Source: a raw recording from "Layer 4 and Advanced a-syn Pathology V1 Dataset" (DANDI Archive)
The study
Alpha-synuclein preformed fibrils, which seed Lewy-like aggregates, were injected into mouse primary visual cortex (V1), and neuronal calcium was later imaged there in vivo. Layer 4 was followed at 3-6 months in Scnn1a-Cre:GCaMP8s mice; other mice were imaged at a more advanced stage.

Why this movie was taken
It is one of many runs collected to follow V1 activity after injection; nobody chose it for what it shows. It films live mouse 1965 at 5 months, by two-photon imaging. The file does not say whether this mouse got fibrils or was a control. GCaMP8s, targeted mainly to layer 4 excitatory neurons, brightens when they fire; it does not label aggregates. The run is labelled DG, read as drifting gratings; stimulus times are not stored. Left: fluorescence, fixed contrast. Right: same field, dF/F above each pixel's 30th percentile in this clip, 0% (black) to +97% (white); falls below baseline are not shown, fine speckle is noise and embossed edges are tissue motion. 150 frames, 0-59.6 s, 0.4 s apart, each averaging four raw frames (10 Hz), so faster events are blurred. Excerpt of raw frames 91-690 of 1500. Frames rigidly aligned and smoothed; bleaching uncorrected. Spatial scale and orientation unknown.

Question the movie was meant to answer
Do labelled cells in this field change in calcium signal during the run, and if so which, when, and singly or together?

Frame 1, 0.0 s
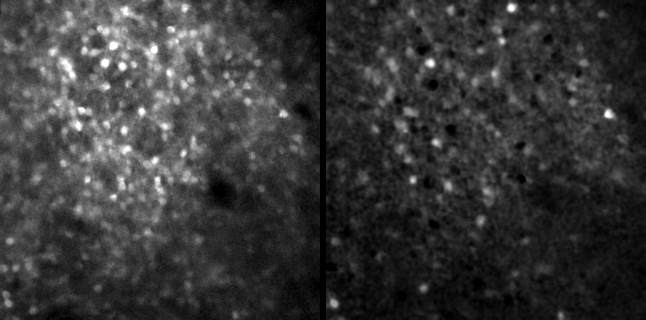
These are mostly layer 4 excitatory neurons of mouse V1, the main cortical target of visual input from the thalamus. Normally each cell combines thalamic drive, recurrent excitation from its neighbours and local inhibition, so a drifting grating excites the cells tuned to its orientation and direction. Spikes let calcium in, and GCaMP8s brightens within tens of milliseconds and fades more slowly. The run asks which cells respond, and whether singly or together, in cortex that may or may not carry alpha-synuclein aggregates; this mouse's treatment is unknown, and the sensor would not show aggregates anyway.

At the start the population is sparsely active. Many labelled somata crowd one part of the field amid a haze of out-of-focus cells and neurites, but only a scattered minority stand well above their own baselines, including one strongly raised cell at the edge of the dense cluster. Some neighbours are at or below baseline, appearing as dark discs, so the whole network is not firing as one. The faint, widespread elevation could be neuropil activity, or simply early signal not yet bleached. The large unlabelled gap beside the cluster is probably a blood vessel. A single frame cannot separate visual responses from spontaneous firing.

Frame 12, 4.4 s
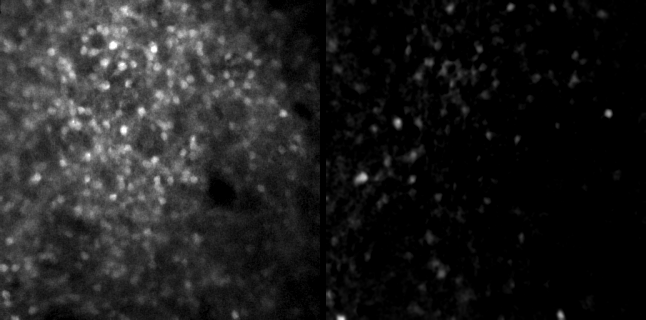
Layer 4 activity passes from cell to cell here rather than rising in one burst. A neuron inside the dense cluster is raised by about 60-70% through 3.6 s, although the brightening haze makes it stand out less, and then drops to about 25% by 4.4 s. A neuron on the cluster's opposite flank from the vessel-like gap is modestly raised until 2.4 s, jumps to nearly 90% by 3.2 s and is still raised at 4.4 s. Another cluster soma stands out only at 4.4 s, having held a moderate signal that the haze had hidden. The bright cell at the cluster's edge climbs to about 120% at 2.4 s and falls to about 40% by 4.4 s, suggesting sustained or repeated firing. These staggered time courses would fit cells with different tuning or spontaneous firing; without stimulus times, neither can be chosen.

The diffuse signal falls by 0.8 s, returns from about 1.2 s to a peak at 3.2 s, then is gone by 4.4 s. That recovery argues against the bleaching I suggested earlier. Shared neuropil activity is possible, but embossed cell edges point to tissue movement, so a focus shift may contribute.

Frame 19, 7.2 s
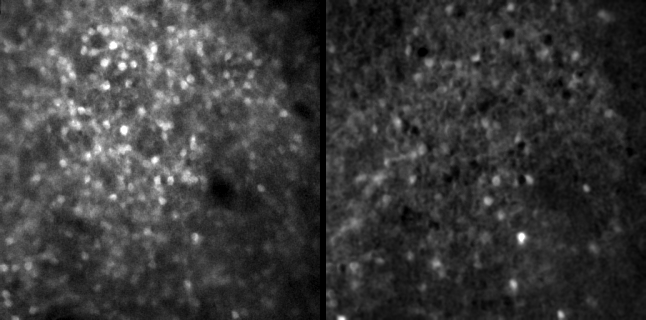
After a quiet spell, two neurons in the sparsely labelled tissue beyond the vessel-like gap become active. One is faint at 6.4 s, flares by 6.8 s and is brightest at 7.2 s, at about twice its baseline. Its neighbour, farther from the cluster, is already raised at 6.4 s and stays up. The first is the better candidate for a firing burst, because it far outstrips its surroundings. The neuron on the cluster's far flank fades by 6.4 s, so activity still appears staggered.

The diffuse signal sinks through 5.2 s, begins returning at 5.6 s and covers the field by 6.4 s. Shared neuropil input, perhaps from a stimulus or arousal, could contribute. Scattered somata stay dark as their surroundings brighten, and a thin neurite-like process emerges at 7.2 s. The landmark somata neither slip sideways nor lose sharpness at that step, so a shift in depth is not needed to explain it, and the process may be a neurite that became active. The dark somata need not be inhibited cells, since a bright soma gains proportionally less from the same added haze.

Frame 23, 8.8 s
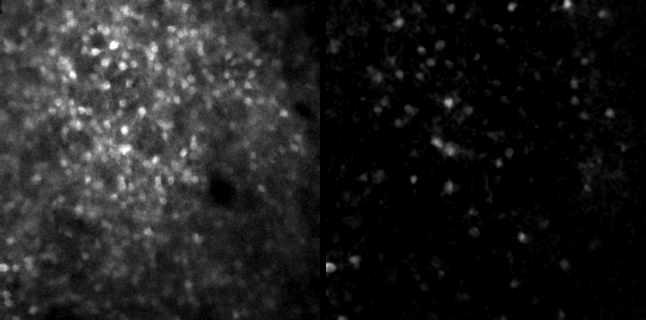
Several layer 4 neurons in the dense cluster become elevated together at about 8.0 s, as the burst neuron beyond the vessel-like gap winds down. That neuron falls stepwise from its 7.2 s peak to about a third of it at 8.8 s. After gratings end in V1, GCaMP8s signal usually halves within a few tenths of a second (median 0.14 s) [PMC10060165], so a fall this slow suggests that firing tapered off rather than stopped at once. Its neighbour also fades.

The clearest newcomer is a soma in the cluster that jumps from about 25% to 70% within one frame and holds its signal through 8.8 s. An elongated patch nearby appears at 8.0 s and resolves into two adjacent cell-like spots. Recurrent excitation or shared visual drive could recruit such a group. The field slips sideways at 8.0 s by less than a tenth of a soma's width, too little to account for the soma's rise; a change of depth cannot be excluded.

The diffuse signal stays high to 8.4 s, then collapses within one frame. The landmark somata barely move then, which favours synchronized neuropil input ending over the tissue moving back. The scattered somata that outlast it are better candidates for cell-specific activity, though not proof.

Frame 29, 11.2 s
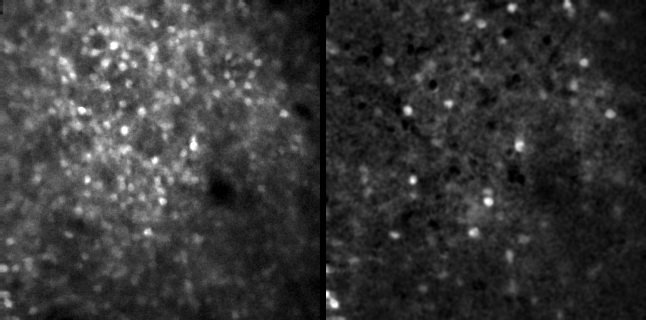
A new set of layer 4 neurons becomes active beside some of the previous group, so activity is still passing between small, overlapping subsets of cells. The paired cell-like spots fade by 9.6 s. The strongest neuron of that group instead brightens again at 9.6 s and stays raised by about 60-70% through 11.2 s, as repeated firing would do. A cluster soma then rises from 9.6 s, peaks at about 10.4-10.8 s and starts to fade. Two touching somata near the cluster's lower-density margin emerge at 10.0 s, and one climbs on to about 80% at 11.2 s. A neuron beside the vessel-like gap flares in a single step at 11.2 s, far beyond its neighbours, as a burst would; the tissue also shifts slightly then.

The diffuse signal returns by 9.6 s and persists. Its rises now begin near 1.2-1.6, 5.6 and 9.6 s, a spacing that makes repeated visual drive of the neuropil plausible. Three cycles without stimulus times prove nothing, however, and the dark, embossed somata show that movement still contributes.

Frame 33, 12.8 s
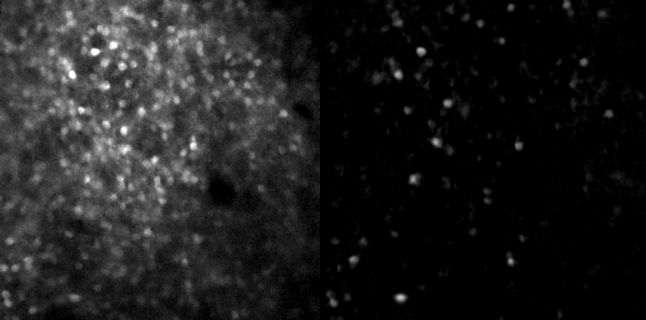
A fresh subset of layer 4 neurons becomes active at 12.0 s as the previous one winds down. Two somata deep in the dense cluster, only faintly raised at 11.6 s, jump together within one frame, while a more central soma builds up from 11.2 s. All three stay bright through 12.4 s and ease by 12.8 s. A neuron in the sparse tissue far from the cluster follows, faint at 11.6 s, clearly raised at 12.0 s and strong by 12.4 s. The burst cell beside the vessel-like gap fades gradually over more than a second, slower than its sensor alone would, so its firing probably tapers; the touching pair also dims.

The diffuse signal drops at 12.4 s and is gone at 12.8 s, while the active somata hold their places. Its falls now come roughly every 4 s, like its rises, which favours repeated neuropil drive, probably by gratings. The late-recruited cells might prefer a late stimulus phase or its offset, but spontaneous firing remains possible.

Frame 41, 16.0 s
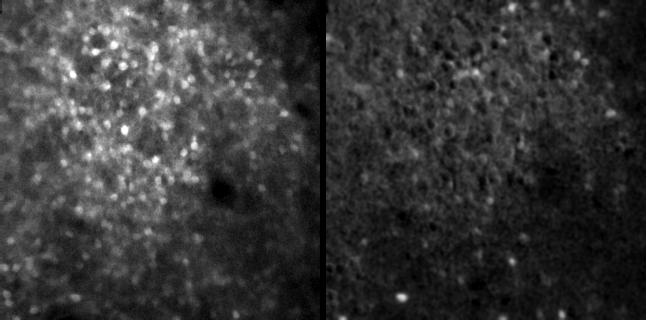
Layer 4 activity first winds down, then resumes in a mostly different set of neurons. Without a new burst, the late-recruited cluster somata dim to about 13.6 s, as firing slackens and calcium is cleared. The neuron beside the vessel-like gap, which burst at 11.2 s, flares again at 14.4-14.8 s and then fades. A repeat about 3.4 s later fits a recurring preferred stimulus phase, or chance spontaneous firing. A cluster soma also emerges at 14.8 s, and a cell at the cluster's lower-density margin strengthens. The neuron in the far sparse tissue halves to about 40% at 13.6 s and climbs again to about 90% by 15.2 s, so it probably fired anew as the shared signal returned.

The diffuse signal is first hinted at by 14.0 s and fills the field at 14.4 s, roughly keeping its earlier rhythm. The field slips sideways by less than a tenth of a soma's width at 14.0 s, one frame before the main rise, and many somata then look dark and embossed. Landmark somata hold still as the haze itself fills the field, so displacement does not make the haze, although a body movement that brought arousal could still have helped to drive it.

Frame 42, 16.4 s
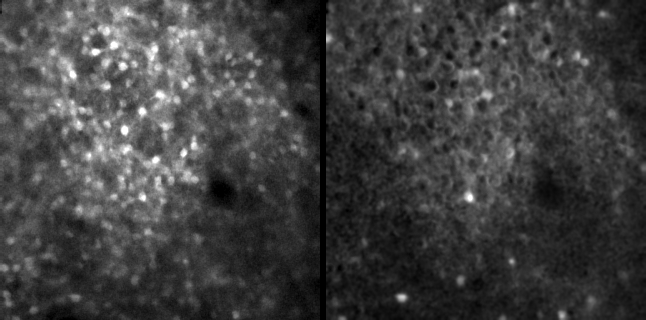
A layer 4 neuron at the dense cluster's margin, on the side toward the vessel-like gap, becomes strongly active within one frame. It rises from about 20% to 80% above baseline and is now the most elevated cell in the cluster, bright in raw fluorescence too, while landmark somata hold their positions. That favours a brief burst of spikes over simple displacement, though a depth change could add to it. A second, more central cluster soma rises more modestly, and a faint one appears in the sparse tissue near the persistently bright neuron, which stays up. Even this step therefore recruits only scattered cells.

A neuron on the sparser flank stands out less, but its own signal hardly falls; the haze around it has risen to meet it. The streaked, shadowed somata give way to rounder, dark-centred rings, as if the tissue were settling slightly. The diffuse signal strengthens further, more so in the tissue toward the gap than on the cluster's far flank, so neuropil activity may be continuing.

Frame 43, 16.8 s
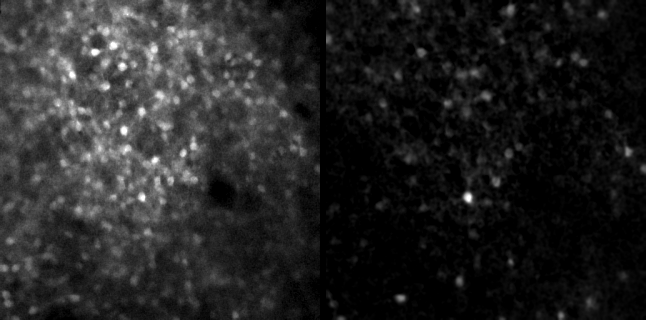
The shared diffuse signal around these layer 4 neurons collapses almost completely within one frame, while a small set of cells stays active. The neuron that burst at 16.4 s remains the most elevated cell in the cluster; because GCaMP8s decays within a few tenths of a second, it is probably still firing. The persistently bright neuron in the sparse tissue dims substantially. A soma near the burst cell changes from a faint ring to a filled spot at an unchanged level, so it is better seen rather than newly active. On the sparser flank the neuron that was raised at 16.0 s keeps fading, and a different neuron several cell widths away stands out instead.

Falls now end near 4.4, 8.8, 12.8 and just after 16.8 s, strengthening the case for a regular 4 s cycle, probably stimulus-locked neuropil input. The fluorescence lost at this step is about twice as large in the densely labelled cluster as in sparse tissue, whereas uniform stray screen light would subtract the same amount everywhere. Landmark somata shift by less than a tenth of a cell width, but movement in depth remains possible.

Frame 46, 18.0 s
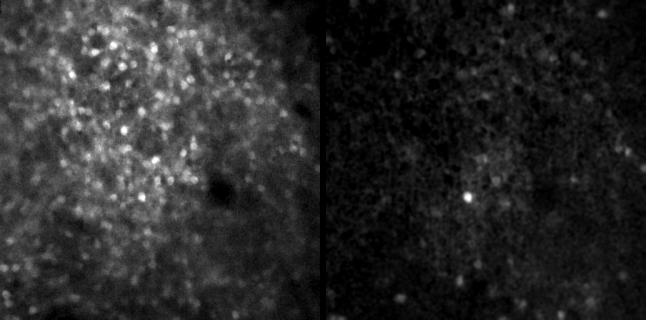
Layer 4 falls into its quietest state so far, then the diffuse signal returns while most somata stay unrecruited. The previous active set fades through 17.6 s, as expected if firing slackens and calcium is cleared. The neuron that burst at 16.4 s also dims, to about half, but doubles again at 18.0 s, by more than the haze around it, so it probably fired again. The persistently active neuron in the sparse tissue weakens and recovers only modestly.

The haze has vanished by 17.2 s. It is back by 18.0 s, roughly 4 s after its last rise, and appears first in the sparse tissue and the part of the cluster toward the vessel-like gap, where it is more than twice as strong as in the cluster's core. Landmark somata hold position this time, which weakens sideways movement as the cause and favours rhythmic neuropil input, though a depth shift remains possible. The dark discs in the cluster need not be inhibited cells: the same added haze is a smaller fraction of a bright soma's baseline.

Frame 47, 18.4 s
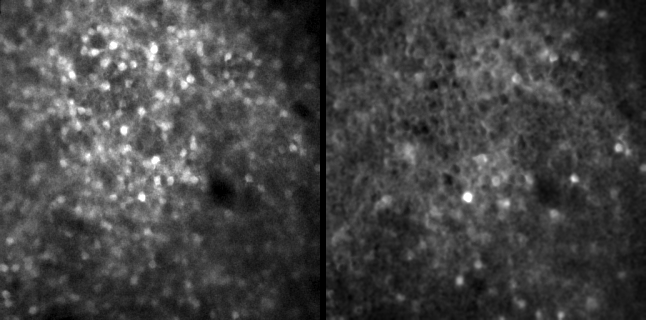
Layer 4 moves from its quiet state into a strong, field-wide rise, with a few neurons far above it. The haze that began at 18.0 s triples in this one frame, to about 32% above baseline, still roughly 4 s after the last rise. The fluorescence added since the quiet state is about twice as large in the dense cluster as in sparse tissue. Stray light would add the same amount everywhere, so synchronous activity in neuropil and out-of-focus cells is more likely.

The burst neuron at the cluster's margin climbs further, probably still firing. A neuron just beyond the gap goes from faint to strong. It lies across the gap from the neuron that flared at 11.2 and 14.8 s and stayed near or below baseline at those times, so it is a separate cell newly recruited on this rise. On the sparser flank, one of two adjacent neurons brightens strongly and the other only slightly, as different tuning could produce. Landmark somata hold position, and most cluster somata rise proportionally less than the haze, remaining as dark discs.

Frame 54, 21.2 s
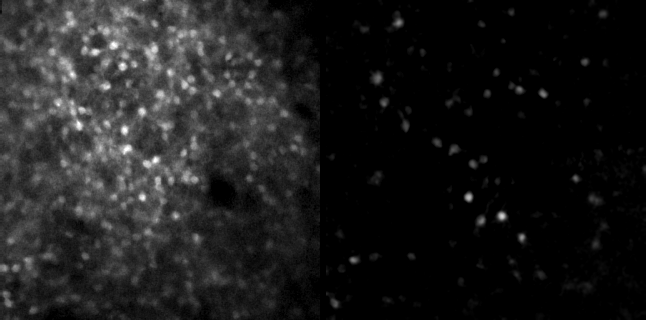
Layer 4 recruits another set of neurons late in the field-wide rise, then the shared signal ends while these cells stay raised. A central cluster soma climbs through 19.2 s, and a touching neighbour outlasts it after 20.0 s, as if two cells fired in succession. New somata across the cluster appear by 20.0-20.4 s, when a neuron at its margin toward the vessel-like gap jumps from 44% to 112% within one frame. That jump is too large to be haze clearing, so a spike burst is likely. The sparse-tissue neuron that burst at 7.2 s is raised again. The earlier burst neuron stays strong to 20.4 s and then dims with the cell beyond the gap, and the once-persistent neuron in the sparse tissue is close to baseline by 20.0 s.

The diffuse signal holds a high plateau through 20.4 s and is lost over the next two frames, vanishing by 21.2 s, again about 4 s after its last loss. Late recruitment near 8, 12, 16.4 and now 20 s is not a rule, because the rises themselves, near 10, 14.4-14.8 and 18.4 s, recruited more cells. Successive gratings of different orientation could do this, but arousal is not excluded. Some faint somata at 21.2 s may merely be unmasked.

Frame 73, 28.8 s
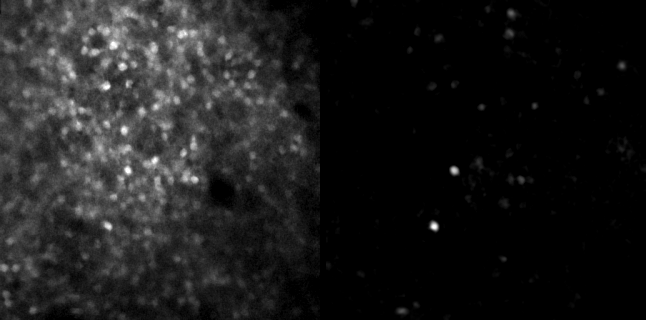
Layer 4 narrows from a broad shared rise to a few strongly active neurons. The neuron that jumped at 20.4 s dims to about half in the lull at 21.6 s, brightens again to about 85% at 22.4 s as the shared signal returns, then fades to near baseline by 25.6 s, as expected if repeated drive re-excited it and firing then slackened. A neuron in the sparse tissue at the field's edge is strong from 22.4 to 23.6 s. Two others, one in the cluster and one at its lower-density margin, emerge clearly by 26.4 s, are the strongest in the field by 26.8-27.6 s and persist at 28.8 s, suggesting repeated firing. They may share tuning or input; one coactivation does not show a connection.

The diffuse signal is strong at 22.4 s, faint by 24.8 s, rises again and is gone at 28.8 s, keeping roughly to the 4 s cycle. At 26.4 s it is confined to the sparse tissue and the nearby part of the cluster on the side of the vessel-like gap. That regional onset favours local neuropil activity over uniform stray light, though embossing at 22.4-23.6 s shows that movement still contributes.

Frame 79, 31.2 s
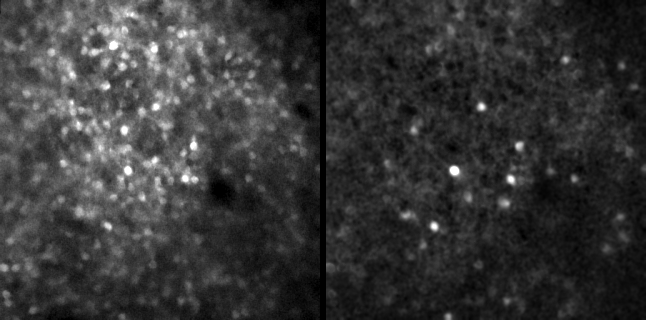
Layer 4 adds neurons to the active pair, so a small group is now firing in overlap. The pair's cluster soma strengthens by 29.6 s and holds, as repeated firing would do, while its partner at the lower-density margin eases by 31.2 s. A more central soma climbs from 28.8 to 30.4 s, and two near the vessel-like gap build through 30.8 s. These climbs continue through 30.0 s, when the haze has nearly vanished, and the somata barely move, so cell-specific firing is likely. Gradual recruitment suits sustained shared drive, though independent spontaneous firing is possible.

The haze was not finished at 28.8 s: it flickers back at 29.2 s. Its main rise starts at 30.4 s in the sparse tissue and the cluster's nearby margin toward the gap, then spreads across the field, about 4 s after the 26.4 s onset. This is the same side that led at 18.0 and 26.4 s, and a consistent leading side suits local neuropil activity, perhaps ordered by the retinotopic map, better than stray light, which would arrive everywhere at once. A tilt in focus is not excluded.

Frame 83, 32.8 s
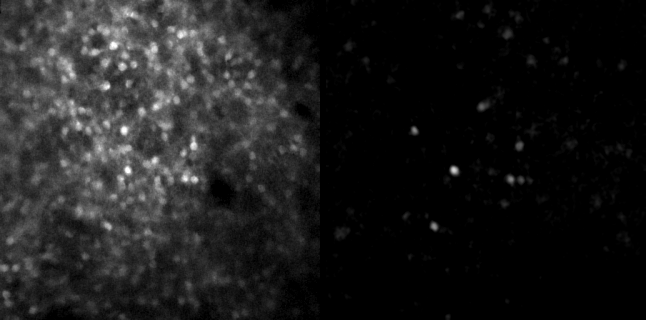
Layer 4 winds down together: the shared signal ends and most of the overlapping group dims in place, as expected if common drive is withdrawn and calcium is cleared. The strongest cluster soma stays near the display limit through 32.0 s, then declines but remains the most elevated; its partner at the lower-density margin fades too. One cluster soma runs against the trend, brightening to 32.0 s while the haze thins, so it probably fired late. A faint patch appears beside the more central soma as that cell weakens, and a neighbour of a soma near the vessel-like gap persists as that soma dims. These could be late-firing cells, neurites or spots unmasked by a small focus change.

The haze clears first beyond the gap and lingers on the cluster's far flank, then is almost gone by 32.8 s, again keeping the roughly 4 s cycle. Landmark somata barely move, favouring neuropil input ending, though a tilted focus shift could also give this uneven loss.

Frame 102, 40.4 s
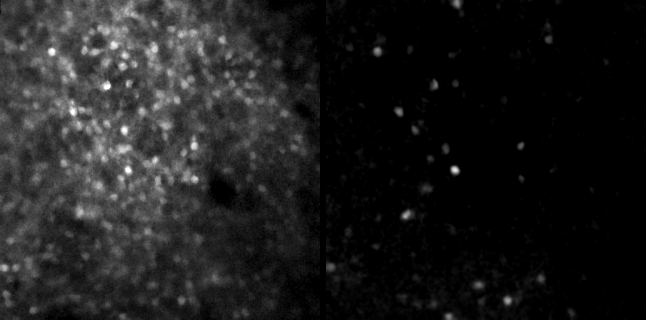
Layer 4 twice returns from quiet to a shared rise, and different neurons within the earlier active group now follow different courses. A soma at the cluster's margin near the vessel-like gap, modest at 34.0 s, reaches the display limit by 35.2 s, stays strong through 38.0 s and is faint by 40.4 s. Its sensor decays in a fraction of a second, so a plateau this long means continued firing, which then tapered off. The long-active cluster soma weakens by 38.0 s, then surges with the haze at 38.8-39.2 s, and a neuron at the lower-density margin does likewise. Repeated drive could re-excite them both. The former partner fades out instead, which weakens my suggestion that the pair shared tuning or input. By 40.4 s new scattered somata are raised, including some in the sparse tissue.

The haze at 35.2 and 39.2 s fits the 4 s cycle. Landmark somata hold still through the first rise, whereas around the second the field jitters sideways by less than a tenth of a soma's width and embosses many cells. A similar haze with and without that jitter favours rhythmic neuropil drive over displacement, though arousal is not excluded.

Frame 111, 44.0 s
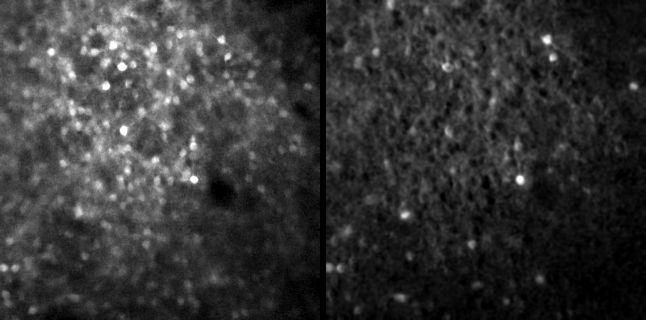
Layer 4 quiets, then begins another shared rise in which different neurons take over. The cluster soma that led at 40.4 s fades in place over more than a second, as expected if its firing tapered off, while the neuron at the lower-density margin stays active throughout and is strongest near 43 s, suggesting renewed firing.

The haze is absent at 40.8-41.6 s and back by 42.0-42.4 s, in step with the 4 s cycle. Landmark somata barely move at that onset, favouring neuropil drive. A neuron on the sparser flank, on the cluster's gap side but well away from the gap, flares then, with a thin process beside it that could be its dendrite. By 44.0 s it has dimmed and a close neighbour is strong, as is a neuron beside the vessel-like gap that was unremarkable at 43.2 s; both are bright in raw fluorescence, so bursts are likely.

The haze thins at 43.2 s, then strengthens with marked embossing at 44.0 s, when the field slips sideways by about a tenth of a soma's width. This second step may combine neuropil activity with movement, so the crescent-edged cluster somata are weak evidence of firing.

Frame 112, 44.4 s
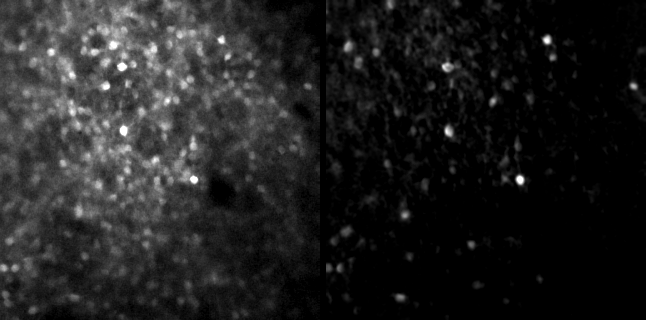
The shared signal around these layer 4 neurons collapses within one frame, while a small active set outlasts it. This is about 4 s after the previous loss, so it fits withdrawal of rhythmic neuropil drive; a trace lingers over the part of the cluster farthest from the vessel-like gap. The neuron beside the gap stays at the display limit, so it is probably still firing. On the sparser flank, the newly active neuron also holds while its earlier partner keeps fading, and the neuron at the lower-density margin dims.

Three cluster somata that came up at 44.0 s, two of them as crescents, hold their signal as the surroundings darken, so they look more distinct without having brightened much. Outlasting the haze makes activity more plausible for them. However, the small sideways slip that arrived at 44.0 s has not reversed, so a crescent beside a bright soma may still be that soma's displaced edge rather than a cell that fired.

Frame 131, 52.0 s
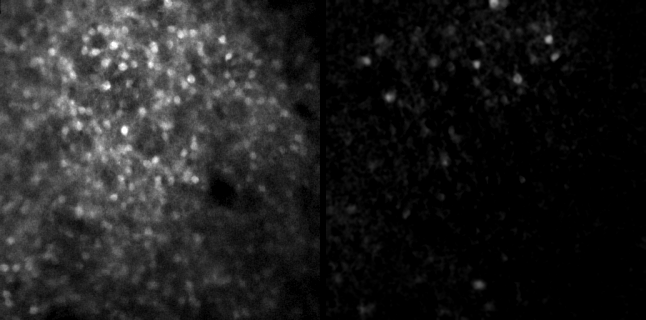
Layer 4 passes through two more shared rises, weaker than many before, and recruits a different few neurons in each. The 44.4 s set is fading by 45.6 s, with the neuron beside the vessel-like gap fading most slowly. The diffuse signal is back at 46.8 s, when a neuron beyond the gap flares briefly. By 48.0 s the signal is concentrated over the dense cluster, and several somata are raised. After a lull at 48.4-49.6 s, the second rise peaks at 50.0 s; as it wanes at 50.4-50.8 s, one cluster soma probably bursts, and it dims by 52.0 s.

The rises still roughly fit the 4 s cycle, and landmark somata barely move at the first, favouring neuropil drive over sideways displacement. Two nearby neurons on the sparser flank exchange the lead: one dominates at 46.8-48.0 s, both are up at 50.0 s, and the other is stronger by 50.8 s, as different tuning could produce. A neuron in the sparse tissue brightens at both 48.0 and 50.4-50.8 s, so some cells probably respond repeatedly. A soma at the field's border is newly bright at 52.0 s, but tissue movement could have brought it in.

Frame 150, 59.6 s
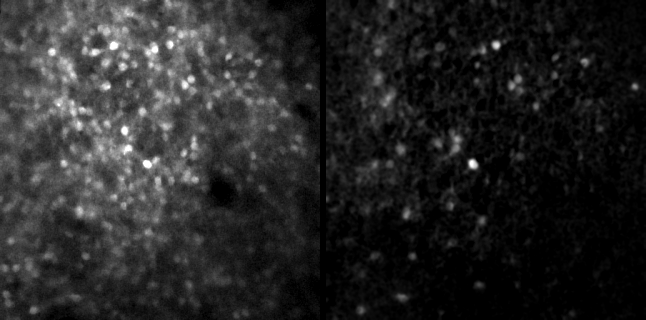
Layer 4 again hands activity between small subsets, and one shared rise breaks the rhythm. At 52.4 s, only 2.4 s after the previous peak, the haze returns weakly while a cluster soma jumps from about 33% to 79% and two others become strong. As that haze fades, a tight group of touching cell-like spots flares at 52.8-53.2 s. An off-beat event like this points to spontaneous or arousal-related drive alongside any stimulus. The group weakens during the next rise at 54.4 s, so it was not merely riding on the haze; it flares again just as strongly at 57.6-58.4 s, as repeated drive could produce. The strong soma stays raised through 58.4 s, then dims as a close neighbour appears. Another soma flares at 56.8 s and weakens by 58.4 s, while one active from about 55 s peaks near 58.8 s.

The haze peaks near 54.8 and 58.4 s keep the roughly 4 s cycle, although the field slips by about a tenth of a soma's width and embosses cells at 54.0-54.4 s. As the haze thins at 59.6 s, another cluster soma leaps from 25% to 70% and is bright in raw fluorescence, probably a late burst; the clip ends before its course can be followed. Overall, cells changed in sparse, overlapping subsets over a recurring shared signal, probably stimulus-driven, but the movie cannot link either to aggregates.

